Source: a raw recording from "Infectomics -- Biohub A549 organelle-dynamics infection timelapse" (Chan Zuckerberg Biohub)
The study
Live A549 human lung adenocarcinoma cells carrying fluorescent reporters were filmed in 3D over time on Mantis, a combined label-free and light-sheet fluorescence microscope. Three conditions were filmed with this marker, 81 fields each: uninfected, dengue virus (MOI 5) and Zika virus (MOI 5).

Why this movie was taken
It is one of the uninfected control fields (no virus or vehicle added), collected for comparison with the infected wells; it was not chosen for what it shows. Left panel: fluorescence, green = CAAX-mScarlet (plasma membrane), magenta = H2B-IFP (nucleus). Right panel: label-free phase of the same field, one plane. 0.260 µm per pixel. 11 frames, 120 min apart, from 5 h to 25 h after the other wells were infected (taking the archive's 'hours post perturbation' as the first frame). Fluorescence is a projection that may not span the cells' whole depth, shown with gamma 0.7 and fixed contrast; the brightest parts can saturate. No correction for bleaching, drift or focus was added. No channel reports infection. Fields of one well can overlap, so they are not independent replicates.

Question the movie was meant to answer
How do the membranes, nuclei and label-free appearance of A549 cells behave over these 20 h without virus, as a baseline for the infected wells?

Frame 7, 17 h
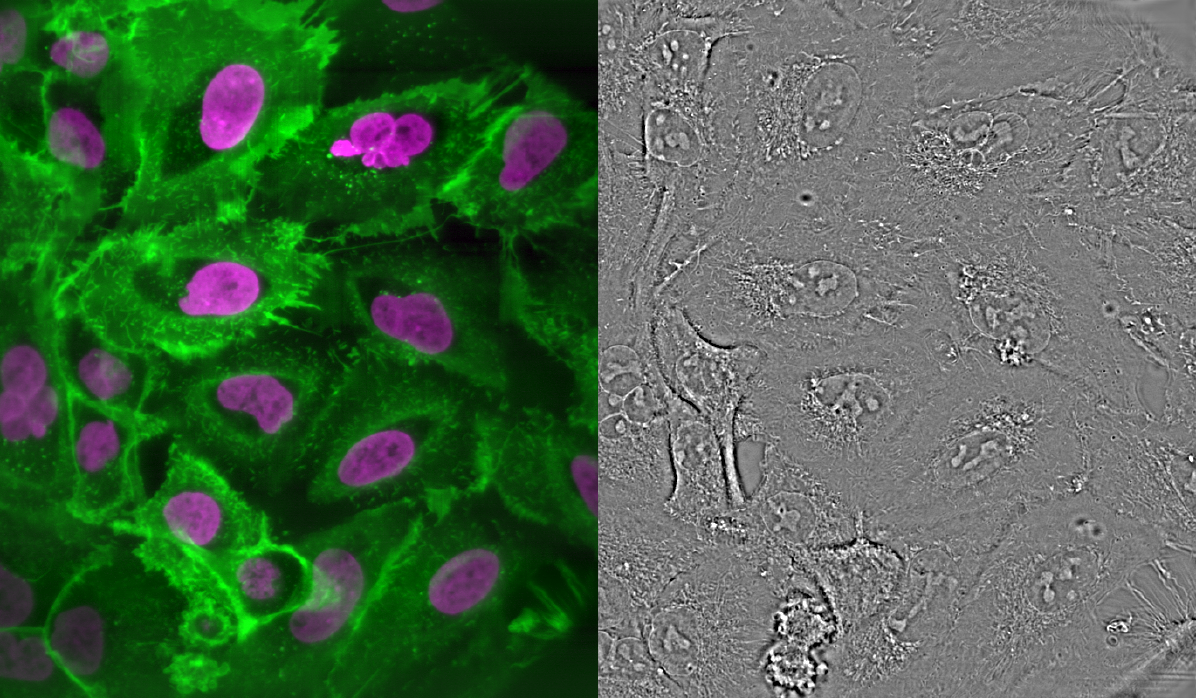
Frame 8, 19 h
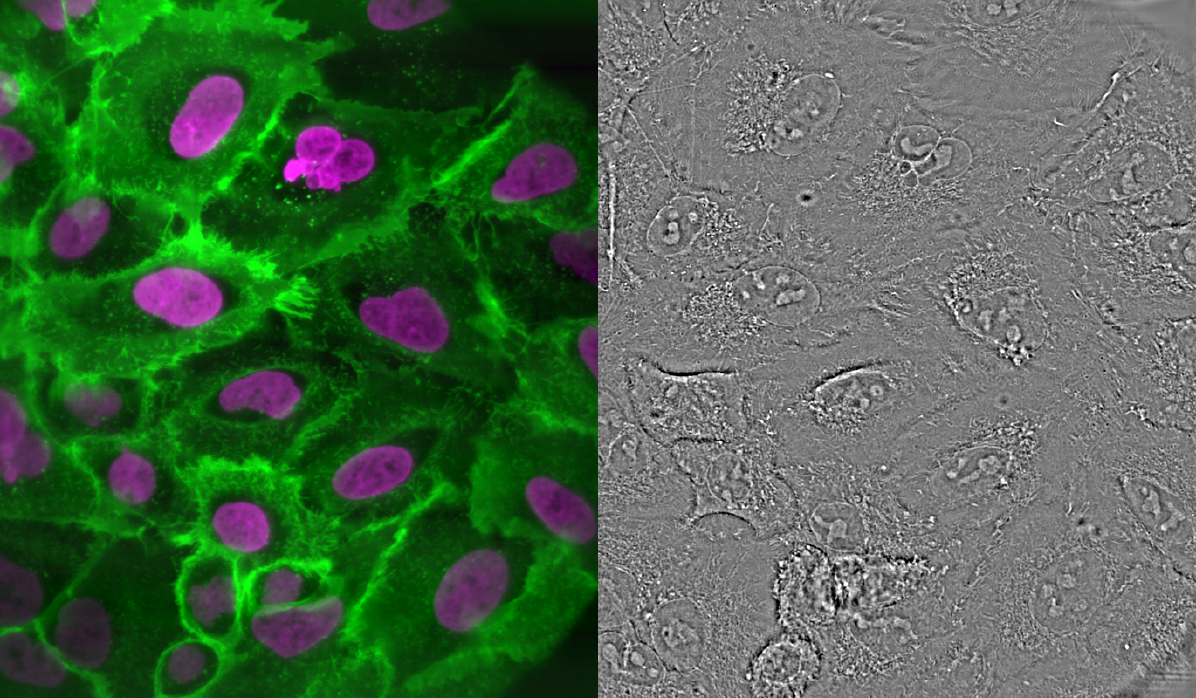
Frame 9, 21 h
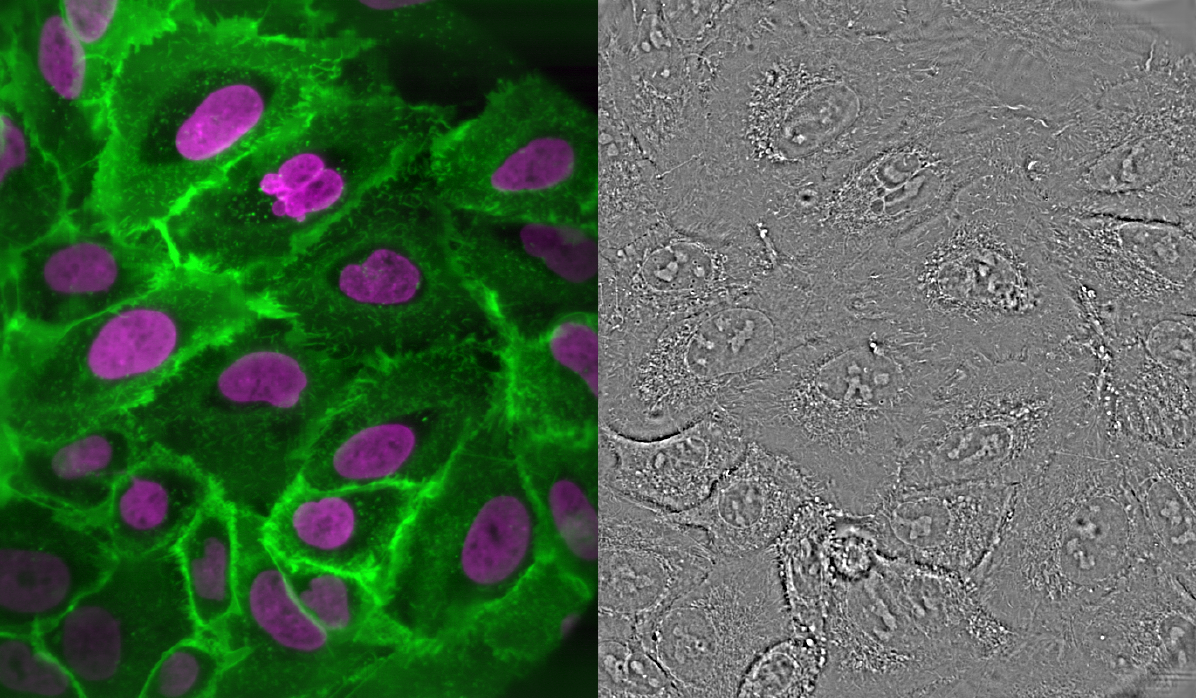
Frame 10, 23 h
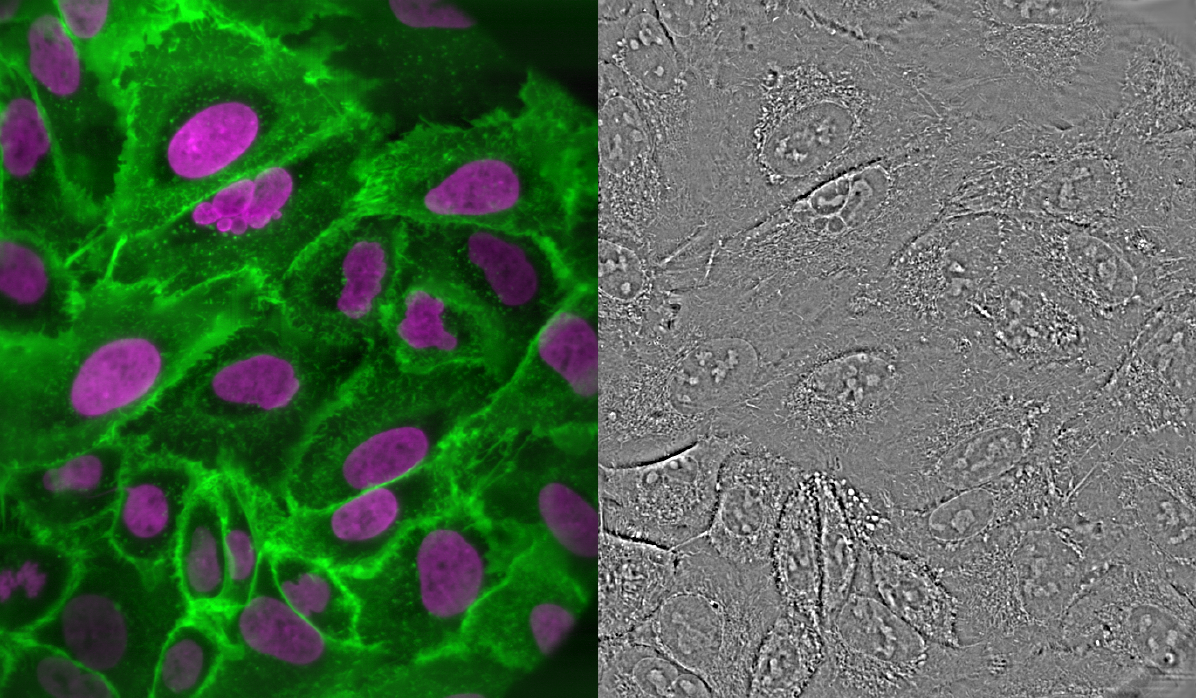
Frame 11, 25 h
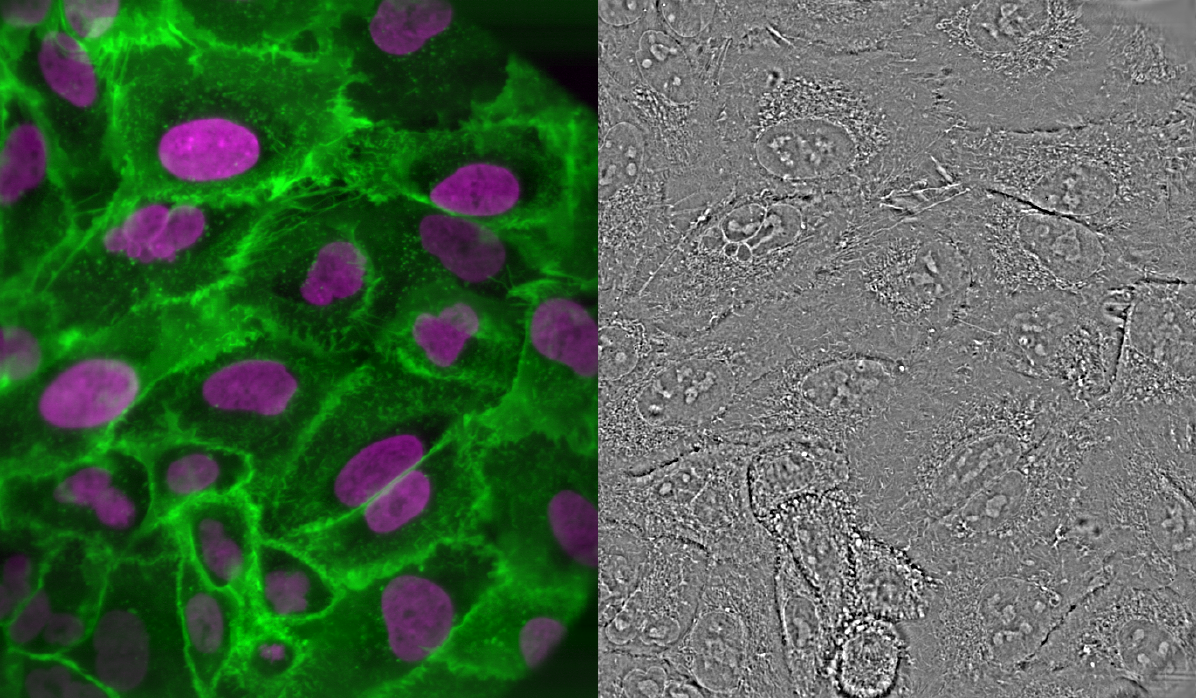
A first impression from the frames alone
A control cell apparently leaves mitosis as three nuclei, two in one cell. Frames: a rough prometaphase-like chromatin mass at 23 h is replaced at 25 h by three small smooth nuclei, two inside one CAAX outline. Inference: a multipolar spindle, or partial cytokinesis failure after missegregation, made a binucleate daughter. This would show, without virus, a birth route for the multipart nuclei seen elsewhere in the field, so a similar shape in an infected well could not be read as viral damage. The frame edge cuts the group, so a neighbour's nucleus could be miscounted.

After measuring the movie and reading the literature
Uninfected cell divides, one daughter's nucleus looks split
In an uninfected dish, one lung cancer cell at the picture edge divided, and within two hours one of its two daughter cells held two touching nuclear bodies that may be two nuclei or one lobed nucleus, an ordinary sight after division in this cell line.

What fails comes first. The title claim needs four tests. Two could be run on nuclear separation and chromatin share, and neither supports the bold version. Spindle polarity and persistence cannot be tested here: frames are two hours apart, there is no z-stack or spindle label, and the movie ends at 25 h.

What is seen, in one cell: a large, dim edge nucleus condenses by 23 h and is replaced by 25 h by smooth bodies A, B and C. Membrane signal stands between A and B on 9 of 9 lines and between B and C on 0 of 9. So the cell appears to have divided in two, with A in one cell and B+C in the other. The visible neighbours are still present.

Are B and C two nuclei? Phase suggests separate rims. H2B does not: the path between them falls only to 0.96 of the dimmer body, as in a neighbour tracked as one bilobed nucleus (about 0.93-1.0), while A-B falls to 0.67. 'Three nuclei, two in one cell' therefore stays possible but unproven.

Could the projection have produced this? In part. It cannot explain the condensed mass or the A-B membrane, but it can merge touching nuclei, hide a thin or tilted membrane, and it distorts chromatin totals: ordinary daughters sum to 118-159% of their mother. I therefore withdraw the conservation argument. The edge crop also cuts both the mother and A. Read against those controls, B+C (about 49-60% of the visible mother) is about one daughter's share or less. That speaks against A being a mere neighbour, and leans against an equal tripolar division with one failed furrow; unequal segregation is not excluded.

Among 12 divisions picked by eye in five fields of the same control well, about 6 had lobed or irregular daughters when first seen, 2 had a split-looking daughter including this one, and in 2 the irregular shape had eased one frame later. This is not a rate, and the fields are not independent. An early, passing lobed shape is thus a serious rival. The multipart nuclei at the top of the field were already so when first seen, so the proposed birth route for them is not shown.

The record has no paper. The nearest opened work scores multipolar division, failed cytokinesis and multinucleated progeny in lung cancer lines including A549; spontaneous cases are filmed in HEK293 and MCF10A. What remains is one unproven untreated A549 example, and a modest caution that irregular nuclei just after division occur without virus in this well.

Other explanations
1) Multipolar (tripolar) spindle with one furrow failing, the first reader's idea: about 20%. For: two-lobed mass, unequal A/B/C. Against: a roughly equal tripolar split would put about two thirds of the chromatin in the two-nucleus cell; B+C is about 49-60% of the visible mother where one normal daughter reads 56-79%. Unequal tripolar segregation is not excluded.
2) One lobed early-G1 nucleus, not two: about 40%. For: saddle 0.96, like a tracked bilobed nucleus; lobing that eased by the next frame in 2 control divisions. Against: separate rims in phase, by eye.
3) A is an off-frame neighbour and B+C is a whole failed cytokinesis: about 5%. For: A touches the edge. Against: B+C would then be expected at about 118-159% of the mother and is at most 60%.
4) A thin membrane between B and C missed by the projection: about 10%. Against: 9 of 9 lines flat while A-B is positive on 9 of 9.
5) Drift, splice or miscounted visible neighbour: under 3%.
Rivals 1 and 2 are alternatives within or beside the best explanation; the figures overlap with it and are judgements. Viral cause is excluded only by the well's label; imaging or reporter stress is untested.

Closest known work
Nearest: PMC12128980 (opened by passages): live imaging of lung cancer lines including A549, scoring multipolar division, cytokinesis failure and multinucleated progeny under CDK2 inhibition versus vehicle. Same: cell line and event class. Differs: focus on drug-treated cells, H1299 and ED1SQ4 shown most fully. Left as new here: one unproven untreated example.
PMC2289843 (opened by passages): H2B-GFP time-lapse of spontaneous multipolar mitoses in HEK293, with a tetrapolar metaphase ending in three nuclei, and unequal chromosome segregation. Same: no treatment. Differs: cell line, poles shown.
PMC13325660 (opened by passages): spontaneous tripolar mitosis at about 1-2% in MCF10A, with polyploid progeny attributed to cytokinesis failure. Differs: not A549.
PMC10858565 (opened by passages): abnormal multi-daughter mitosis in A549 with epirubicin or cisplatin.
PMC5303270 (opened by passages): Zika and dengue raise multipolar spindles in HeLa above mock; fixed cells.
PMC5438690 (opened by passages): binucleated cells also counted in ordinary 2D cultures of three lines, more in spheroids.

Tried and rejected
H2B conservation as proof of lineage: rejected, because control daughters sum to 118-159% of the mother and condensed masses to about 47-55% (two cells). The mother in the 006002 control is one of two adjacent nuclei; with the other, its daughters give 125% instead of 135%. A single-line H2B dip as proof of two nuclei: rejected. A texture search for condensed chromatin ranked the target 93rd of 878 because its H2B is dim; used to find examples, not for a rate. No overlapping field showing the cut-off side was noticed by eye. The bright multipart nuclei at the top of the main field were multipart when first seen, so no mitotic birth can be assigned. A thin H2B thread between two nearby nuclei at frames 8-10 was not pursued.

